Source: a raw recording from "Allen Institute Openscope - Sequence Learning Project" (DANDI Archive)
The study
Head-fixed mice on a running wheel passively watch three 2 s greyscale natural movie clips (A, B, C) while two-photon imaging covers four visual cortical areas at two depths each. It asks whether cortical neurons come to predict a learned sequence, and whether this is common to several areas.

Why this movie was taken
One recording of many, not chosen for its content. It comes from a training session with no earlier one on record, 52 min in, in the random-order block after 500 A-B-C repeats. Awake male mouse 686381, 119 days, Cux2-CreERT2;Camk2a-tTA;Ai93; V1, 271 µm deep. GCaMP6f in upper-layer excitatory neurons brightens when a cell fires. Left: fluorescence. Right: same field, dF/F against each pixel's clip median, 0% black to +37% white; activity present for most of the clip is hidden there. Speckle is noise. 142 frames, 0-59.33 s, about 0.42 s apart (4 raw frames averaged); 1.19 µm pixels; smoothed, authors' motion correction. Onsets (s): A -1.3, 12.8, 18.8, 22.8, 32.8, 46.8, 58.8; B 10.8, 16.8, 24.8, 26.8, 28.8, 30.8, 34.8, 48.8, 54.8; C 0.7, 2.7, 6.7, 14.8, 20.8, 36.8, 40.8, 44.8; grey 4.7, 8.7, 38.8, 42.8, 50.8, 52.8, 56.8. Running: 0-1 cm/s until 45 s, then 3 s means 9, 36, 31, 0, 2.

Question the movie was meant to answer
Which cells change brightness, when, and does this relate to the clips, grey screen or running?

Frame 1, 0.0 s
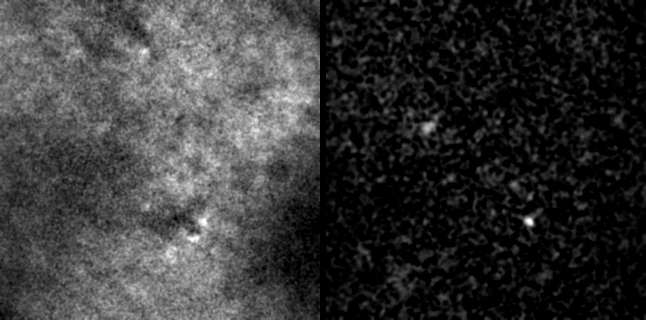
This is a thin optical plane through upper-layer V1 of an awake mouse, where Cux2-lineage excitatory neurons carry GCaMP6f. These pyramidal cells receive visual drive through layer 4 and from neighbouring and higher areas, balanced by unlabelled local inhibition. When one spikes, voltage-gated channels admit calcium, which binds GCaMP6f; the signal rises within roughly a tenth of a second and takes several tenths or more to fade, so each frame reports recent firing rather than single spikes. In other work, such cells fire sparsely and selectively to natural movies, and running often raises their gain. Here the order of the clips is random after 500 A-B-C repeats, so image responses can be compared with responses to a broken sequence, and later with running.

Now clip A is about 1.3 s in and the mouse is nearly still. The population is mostly quiet: only two compact sources stand clearly above their own medians, the stronger beside a dark, probably vascular shadow, the other farther up in the neuropil. Both are probably somata, though the small bright one could include a dendrite. The diffuse glow is mostly out-of-focus neuropil, which hides resting cells. One frame cannot show whether clip A drove either cell.

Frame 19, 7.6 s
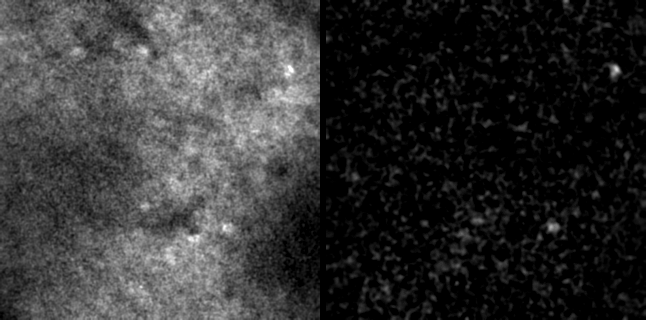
Sparse firing passes from one small set of cells to another rather than the population brightening together. The two cells active during A have faded by 0.6 s into the first C (1.3 s), when two neighbours beside the upper vessel-like shadow are bright. Both are still bright at 2.5 s, one as a ring typical of a soma whose nucleus excludes GCaMP6f, joined by a source at the lower edge. By 3.8 s, 1.1 s into a repeated C, the pair is back near baseline, so its firing had stopped or slowed enough for calcium to be cleared.

Grey screen brings little firing, but not silence: 1.2 s in (5.9 s), one cell beyond the upper vessel fires strongly, and it is already fading at 6.3 s as a weak second source appears. Now, 0.9 s into another C, two different cells are active, one near the upper vascular region's far flank and one beside the lower shadow. The pair stays silent, so C alone does not reliably drive it; adaptation, fluctuating shared input or spontaneous firing could explain this. With the mouse nearly still, running cannot.

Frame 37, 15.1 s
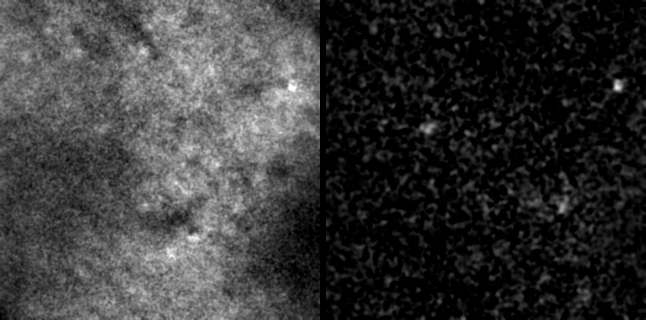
A brief wave of shared excitation crosses the population during grey, so the grey screen does not reliably silence this network. One pyramidal cell in the lower field begins to brighten 1.7 s into C (8.4 s) and is strong, with a dendrite-like process, at 8.8 s, so its spikes began late in C. By 9.3 s, 0.6 s into grey, several other cells have joined it; through 10.5 s the membership changes while the neuropil stays raised. The mouse is nearly still, so this is probably internally generated input or an arousal shift; an offset response or expectation is also possible.

The burst is gone by 0.6 s into B, but B then recruits its own cells: two flank cells are bright at 1.0 s, and by 1.4 s (12.2 s) a soma low in the field, below the lower shadow, is the strongest. Diffuse neuropil signal follows the clips: it peaks mid-B and drops at B's end, then stays low through the first 0.7 s of A and recovers by 1.1 s. A recruits no clear cell then; only a faint line, probably a dendrite, shows above the lower shadow at 1.5 s. At 15.1 s three sources brighten, the strongest near but distinct from the previous C's upper cell; at 0.3 s into C, they could still reflect late A.

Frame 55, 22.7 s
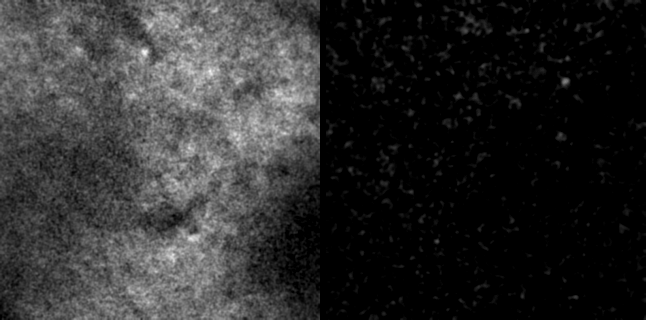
The images now leave a repeatable mark on the neuropil, while single cells stay sparse. The strong upper cell present as this C began has faded by 16.4 s, when two weak sources have replaced it. B lifts the diffuse signal from 0.5 to 1.3 s (about 4-5% above its median) and lets it fall by 1.7 s, as the first B did, though more strongly; A again dips at 0.6 s and peaks at 1.4 s, as before. The mouse is still and the fine structure does not shift, so this is probably pooled visual input to axons and dendrites. In other work, V1 neuropil responses are more reliable than those of nearby cells (PMC5519560).

One cell also repeats: the low soma bright at 1.4 s into the first B fires again at 1.3 s into this one (18.1 s), with a weaker source on the lower flank. In A, a source beside the lower shadow is weakly active at 0.6-1.0 s.

At 21.5 s, 0.7 s into C, two compact sources, probably somata, and an elongated process are bright. The process is probably a dendrite, with calcium admitted by back-propagating spikes or local input. By 22.7 s it and one cell have faded and the other is dimmer, as expected when firing stops. None of the three stood out at 0.3 or 1.6 s into the previous C. The field is dim late in both Cs.

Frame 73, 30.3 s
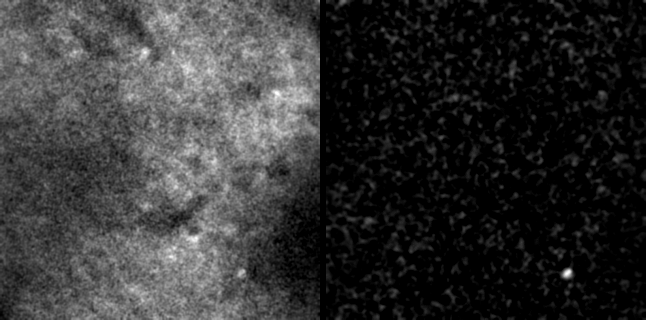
With B shown repeatedly, at least one cell answers at the same point of the clip, so a repeated image can bring back a response. A soma beside the dark lower flank, visible at 1.3 s into an earlier B (18.1 s), is weak at 1.3 s into this run's first B, clear at 1.4 s into the second (28.2 s) and strongest at 1.5 s into the third (30.3 s). The low soma that led two earlier Bs is only weak in the second and does not stand out in the third, so reliability is partial, as expected of sparse cortical responses to movies.

Other firing is not obviously tied to B. A ends with a short burst of about six sources in the upper field at 1.6 s (24.4 s), mostly gone by B's onset. At 29.0 s a pyramidal cell below the upper vessel-like shadow is bright; given indicator delay, it may have spiked late in the second B. A cell at the opposite upper flank flares at 29.5 s, 0.7 s into the third.

The source beside the lower shadow fires at 0.8 s into A, as in the previous A. The diffuse signal again rises by 0.5-1.0 s into each B and is low around its end, strengthening clip-driven neuropil input over movement. Running is still negligible.

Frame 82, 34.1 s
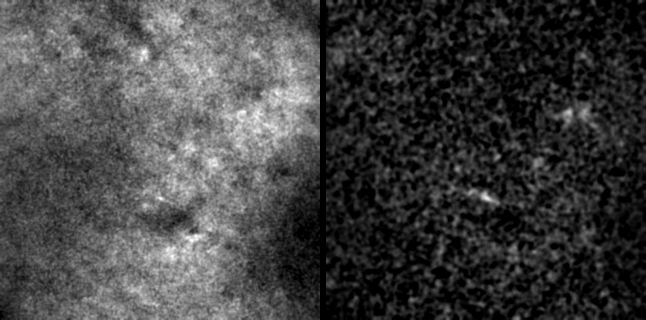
The lower-flank soma now fires near the same phase of three consecutive Bs, so a B response is the likeliest reading. Bright 1.5 s into the third B, it has faded by 0.3 s into the fourth, then brightens weakly again at 31.6-32.0 s, 0.8-1.2 s into it. A second cell, at the opposite upper flank, behaves alike: it is very bright at 31.6 s, 0.8 s into B, having also flared 0.7 s into the previous B. It loses about three-quarters of its signal within 0.4 s, suggesting a short burst followed by rapid calcium clearance.

A recruits another set. The source beside the lower shadow fires at 33.7 s, 0.9 s into A, close to its phase in the two earlier As. By 34.1 s it has faded, a process, probably a dendrite, lights up above that shadow where a fainter one appeared late in an earlier A, and two patches at the upper flank strengthen. Diffuse signal drops early in A and rises by 1.3 s, just as in the three earlier As sampled. This dip and peak are therefore A's own time course in the neuropil, not a dip tied to clip changes in general, and need no movement to explain them. The mouse is still, so running cannot explain any of this.

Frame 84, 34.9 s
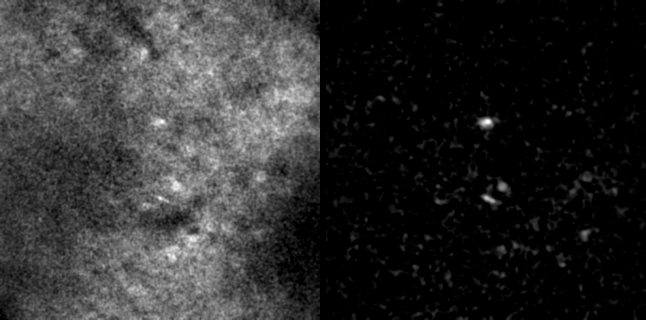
Late in A, excitation passes through a small set of cells in about a second, and most of what now shows at 0.1 s into B probably reports spikes fired during A, given indicator delay. At 34.5 s, one of the weak upper-flank patches has become a compact, very bright soma, and the process above the lower shadow has peaked. By 34.9 s that soma is near baseline, so its burst was brief. The process is fading, while a cell midway up the field, already rising 0.4 s earlier, is now the strongest source.

A rounder source, probably a soma, appears beside the process only as it dims. No connection is visible, so it cannot be called the parent. The process appeared while the diffuse signal was high and kept brightening as that signal fell, so its calcium does not simply follow the field-wide neuropil; local calcium entry is likelier, though a focus shift remains possible. Diffuse signal is low again at the passage from A to B, as at the start of earlier Bs, which fits input following the clips. Running is still negligible.

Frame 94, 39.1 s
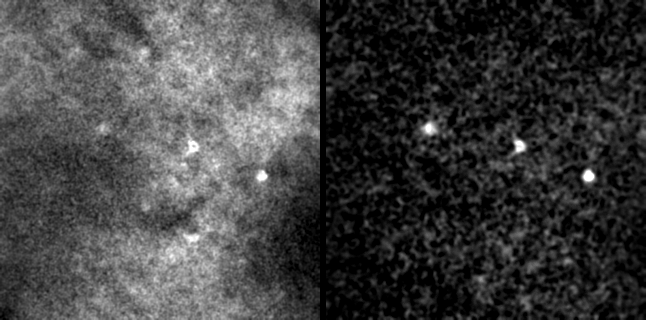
A handful of cells fire together early in B, C recruits a few more, and three are strongly active 0.3 s into grey. At 35.3 s, 0.5 s into B, the mid-field cell from late A is joined by the soma beside the dark flank and two lower-field cells. The mid-field cell peaks 1 s into B (35.8 s), so it kept firing past the clip change; it fades through 36.2 s and is near baseline by 37.0 s. C begins quietly, with one lower-field ring, a soma with a dark nucleus. The source beside the lower shadow that had fired in A now fires strongly in C, with another below it, from 37.9 to 38.3 s, so it is not exclusive to A.

Two of the three cells now bright, the central ring and the soma beside the dark flank, were also active together mid-B. Both fell silent in between but were already rising at 38.7 s, just before grey began, so their spikes started late in C and carried on. Because the preceding images differed, shared recurrent input or arousal may recruit them, though chance overlap is possible. Diffuse signal is raised too, whereas it is low when one clip follows another late in B or C: it rose into the earlier grey wave as well. Running remains negligible.

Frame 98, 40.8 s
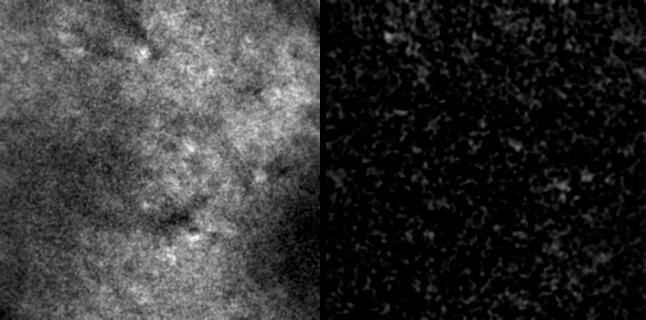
Firing recruits more cells during grey and then stops before C arrives, so most of it is too late to be left over from late C spikes. The central ring cell becomes a filled spot at 39.6 s, 0.8 s into grey, its dark nucleus now masked, probably by strong cytoplasmic signal. A neighbour just below it lights up with a short process, as do a cell at the far flank, very briefly, and several weaker sources lower down. At 40.0 s one lower cell strengthens, while the ring and the dark-flank soma hold their signal, suggesting continued spikes.

At 40.4 s these three are still clearly above baseline although the far-flank cell and the diffuse signal have dropped. By C's onset, 0.4 s later, all three have lost most of their calcium and the field is nearly silent. Clearance takes several tenths of a second, so their firing must have ended while the screen was still grey: shared input has probably been withdrawn. The earlier grey wave also built up over about a second after C ended, which favours a delayed offset response, but the first grey recruited only one strong cell, so shared arousal or recurrent input remains possible. Running cannot explain it.

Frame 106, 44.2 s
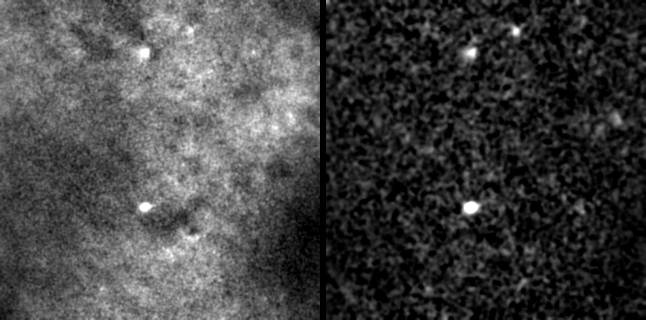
Sparse firing crosses C, then two pyramidal cells become strongly active in grey. An upper-flank source is strong from 0.4 to 0.9 s into C and gives way to weak neighbours. What looks like the same process seen during A above the lower shadow brightens late in C and peaks at 42.9 s, 0.1 s into grey, as a soma beside the upper vessel begins to rise.

By 43.8 s the process has nearly faded, while a soma at the near end of the lower shadow is very bright and the diffuse signal is up. A process-then-soma order also occurred late in A, but there the rounder source lay at the other end of the process; this is a different cell. With two different followers, and a lag too long for a dendritic signal simply reaching its soma, the process is probably not announcing one parent cell. Independent inputs to separate cells are the simpler reading. That the process recurs after both A and C also argues against a strict tie to one image.

Both somata remain bright at 44.2 s, joined by a source near the upper edge. The previous grey's central ring is not among them, so any delayed offset response does not recruit exactly the same cells each time. Running is negligible.

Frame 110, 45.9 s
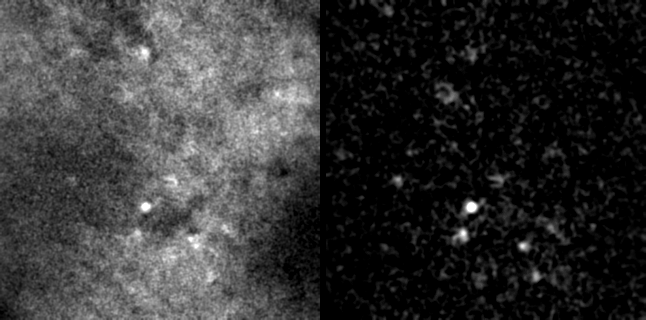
One pyramidal cell beside the lower shadow keeps its calcium high from grey into C, while the population around it changes. It probably spikes repeatedly, because it stays about 37% above its median for some 2 s without decaying. The other cells active in grey stop: the source near the upper edge is almost gone by 44.6 s, and the soma beside the upper vessel fades gradually.

A lower-field cell is bright 0.2 s into C, too early to be sure C drove it, and has lost about half its signal by 45.9 s. A source above the shadow lights up at 45.4 s and quickly weakens, then two others brighten around the shadow, with a faint ring higher up.

The mouse starts running sometime after 45 s, but the diffuse signal drifts down rather than up, so no general gain increase shows yet. A decline after the first second is also what earlier Cs did when the mouse was still, so the clip's own neuropil time course explains the fall better than withdrawal of input by running or a change in focus.

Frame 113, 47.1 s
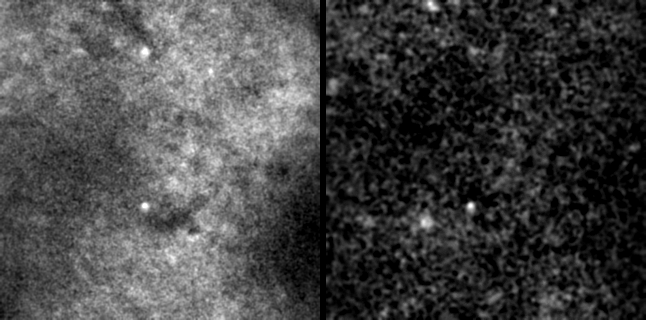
The long-active cell beside the lower shadow winds down late in C, and the quiet field then gives way to a broad rise 0.3 s into A. Its calcium falls over about 0.8 s, so firing probably slowed or stopped, though it remains visible above its median. Its neighbours drop out faster. A lower-edge source flares at 46.3 s, late in C as it did in the first C, and is nearly gone by 46.7 s, when a cell higher on the far flank appears briefly.

By 47.1 s the diffuse signal is up by about 5% in every part of the field, with few cells standing out: one to the flank of the fading cell and one at the upper edge. Earlier As, seen by a still mouse, were at or below the median at this phase, so A's onset alone does not account for it. A brief rise in shared input as running begins, averaging 9 cm/s here, is the likelier cause, although this is one event and the exact start of running is not known. The rise covers the whole field and the tissue shows no lateral shift, but a small axial movement cannot be excluded.

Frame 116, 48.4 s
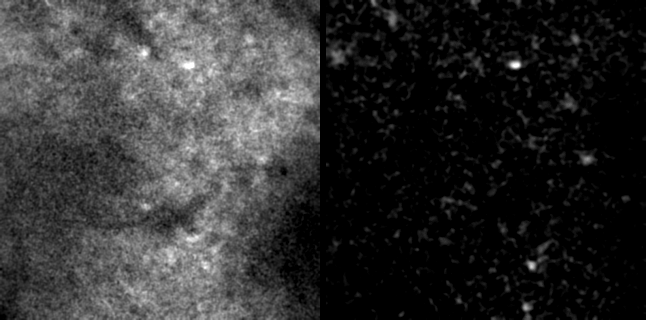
While the mouse runs, the neuropil largely keeps the rhythm that A gave it at rest, so there is no sustained running-related gain increase in this interval. The broad rise at 0.3 s into A collapses by 47.5 s (0.7 s), returns at 48.0 s (1.2 s) and falls again by 48.4 s. Earlier As also dipped at about 0.6 s, peaked at 1.2-1.4 s and then fell; only the initial rise is unusual. The source beside the lower shadow that fired at 0.6-1.0 s into three earlier As is weakly active again at 0.7 s.

At 48.4 s, as running averages 36 cm/s, the lower vascular shadow shows a long thin branch about twice as dark as usual, for this one frame. The bright resting somata near the two shadows do not dim beyond the slight field-wide fall. A momentary axial shift or a change in the vessel could darken the branch, but a large focus change is unlikely.

An upper-field source appears at 48.0 s and becomes very bright at 48.4 s, 1.6 s into A. A compact lower source with a short process, one at the lower edge and one at the far flank also appear. These are probably cells spiking, driven by A or arousal, though some could be structures brought briefly into focus.

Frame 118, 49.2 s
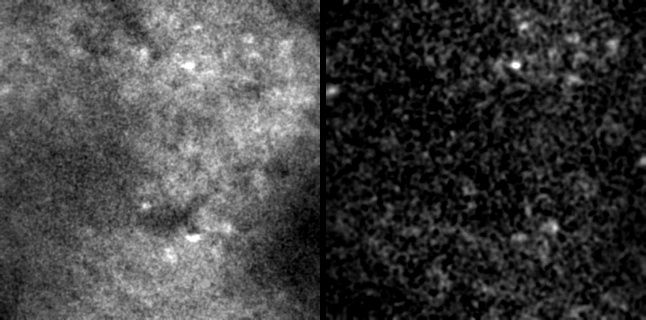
B drives its usual neuropil rise in the running mouse while a few cells fire. By 49.2 s, 0.4 s into B, the diffuse signal is up about 4%, within the range of earlier Bs seen at rest and as early in the clip. Running therefore neither abolishes B's response nor visibly amplifies it. Several weak sources appear along the upper flank, where the rise is strong.

The soma beside the lower shadow, at its usual level at 48.4 s, brightens above it at 48.8 s, as A gives way to B. Its rise exceeds anything it showed at rest, so it probably spiked, although a small focus change may contribute. The long vessel branch has gone, so whatever darkened it lasted less than a second. The lower source with the short process is gone too, so it either fired briefly or was only briefly in focus.

The upper-field source stays active from 48.0 to 49.2 s. Its apparent rebound follows the surrounding neuropil: above its local surround it merely dips by about a third and partly recovers. Sustained or repeated spiking explains this more simply than several changes of depth.

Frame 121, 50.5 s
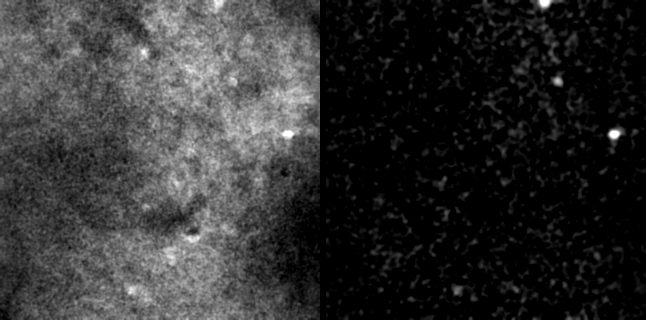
B again brings in cells at its characteristic times, even during running. The low soma that fired at 1.3-1.4 s into earlier Bs brightens weakly at 1.3-1.7 s (50.1-50.5 s), its usual phase, which supports a B response carried by this cell. The far-flank source rises with it and is the strongest compact cell at 50.5 s, and a source at the upper edge strengthens as its neighbour there fades.

Earlier in B, activity in the upper field passes between adjacent structures. At 49.7 s, 0.9 s into B, the active source is joined by one touching its lower side; by 50.1 s only this second source is clear, and by 50.5 s neither stands out. Two neighbouring cells firing in turn could produce this, as could one obliquely oriented dendrite passing through a shifting focal plane.

The soma beside the lower shadow returns to its resting level, as clearance after a burst would predict. The diffuse signal, highest around 49.7 s, drops while running stays fast on average, just as it does late in B in a still mouse. This again argues against a sustained running-related gain increase. At its peak the rise is slightly stronger in the upper field, so a small tilt or axial movement may add to it.

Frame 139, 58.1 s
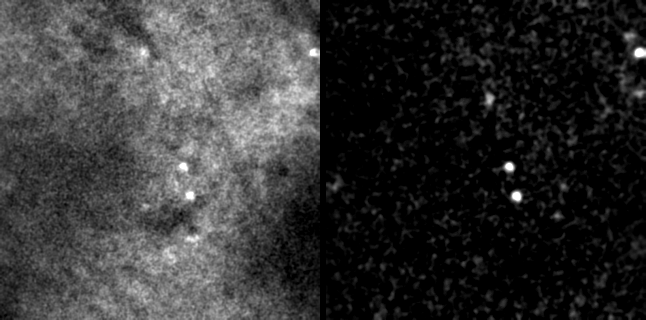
Grey again releases group activity, and some of its members have fired in earlier grey periods. The sources bright late in B have faded by 51.8 s, so the field is quiet 1 s into grey despite fast running on average; two other cells fire at 52.2 s. By 53.0 s four sources, probably somata, are bright: two above the lower shadow and two on the upper flank. Three remain bright at 54.3 s, probably with repeated spikes, and at 54.7 s five are active, including a lower cell seen in the grey at 40.0 s.

One cell above the shadow persists weakly into B, is silent as B ends, and is strong again in the next grey. Its partner now is the cell just below the central ring, which also fired in grey at 39.6 s; an upper-flank cell from the 9.3 s grey wave joins too. A delayed offset response, or shared input while image drive is absent, could favour these cells.

B itself brings back the far-flank source and the low soma at 1.6 s (56.4 s), both also active late in the previous B, as the mouse now stands nearly still. The diffuse signal rises to mid-B and is low at its end, as in every B so far, so running is not needed for that rhythm.

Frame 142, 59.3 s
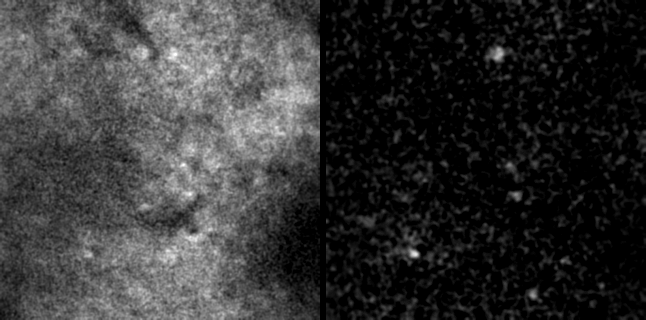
The grey-period group starts to shut down before clip A arrives, so A's onset did not start the shutdown. The two sources above the lower shadow are already dimming by 58.5 s, while the upper-flank source stays very bright and then loses most of its signal by 58.9 s, 0.1 s into A. Firing probably stopped at slightly different times in each cell as shared drive waned, leaving calcium to clear. This resembles the grey activity that collapsed before C, and fits either a transient offset response or a passing internal fluctuation.

By 59.3 s, 0.5 s into A, a soma-like source beside the upper vessel and a compact source on the lower flank are active. The latter was already faintly visible at 58.9 s, so spikes late in grey may have started it. The diffuse signal shows no broad rise and stays near its median. Earlier As also lacked a rise at this phase when the mouse was still, so the exception is the rise at A's onset as running began, where arousal or movement probably contributed.

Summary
Upper-layer pyramidal cells fired sparsely, in small groups that changed within about a second. Visual and recurrent input, balanced by local inhibition, probably lets few of them spike at once. GCaMP6f reports the calcium that enters, and each cell fades as it clears calcium.

The images still left a repeatable trace. The diffuse neuropil signal followed each clip: up by 0.5-1 s into B and down by its end, a dip then a peak at 1.2-1.4 s into A, and an early high then a decline in most Cs. A few cells repeated too. A low soma fired at 1.1-1.7 s into six of nine Bs (12.2, 18.1, 28.2, 36.2, 50.5, 56.4 s), weakly in three. A lower-flank soma fired in five Bs (18.1, 26.1, 28.2, 30.3, 32.0 s) and then stopped. A source beside the lower shadow fired at 0.6-1.0 s into four As (19.8, 23.6, 33.7, 47.5 s), but also strongly in one C (38.3 s).

Groups fired together in grey at 9.3-10.5, 39.1-40.4, 43.8-44.2, 53.0-54.7 and 57.6-58.5 s; the first grey held only one strong cell. Several groups ended before the next clip. One cell beside the lower shadow stayed bright for over 2 s across grey and C.

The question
Mostly answered for the clips. Neuropil time course depended on which clip was shown (fewer than 1 in 1000 label shuffles did as well), and populations at matched times were slightly but reliably more alike within a clip than between clips. The clip brightness changes scale with tissue fluorescence rather than adding equally, so stray screen light does not explain them. B and C curves of similar shape appear in V1 of this mouse 18 days later and of another mouse seeing A-B-C in fixed order. Most single cells were unreliable, as in other movie experiments, where V1 cells fire in sparse, well-timed episodes (PMC8397750). With few repeats and hundreds of sources, the individual cells remain candidates.

Grey did not silence the network: about twice as many sources were active per frame as during clips. The same held in this mouse's V1 on the later day, but not in clips from AM, LM or PM.

Running is largely unresolved. In one bout there was no sustained rise; the diffuse signal kept its clip rhythm apart from one early rise (47.1 s). Nothing here tests sequence prediction.

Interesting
1. Neuropil tracked the clips more faithfully than most cells. It pools many axons and dendrites, and in other work is more reliable than nearby somata (PMC5519560). I am confident of the clip-locking, less of its source: local cells, feedback and thalamic axons other than the labelled ones cannot be separated. Labelling afferent axons during the same clips would help.

2. Grey groups shared members. Cells above the lower shadow and on the upper flank recurred in grey (9.3 and 57.6 s; 39.6 and 57.2 s; 40.0 and 54.7 s; 53.0 and 58.1 s), more than shuffled periods predict. This could be a delayed offset response or internally generated shared drive. Confidence is moderate. Align more grey periods to clip offset and add pupil size.

3. A process above the lower shadow lit up three times (14.3, 34.5 and 42.9 s), twice followed by a rounder source, but a different one each time. It is probably a dendrite of a cell outside the plane. Confidence is low; sparse labelling and volumetric imaging would find its soma.

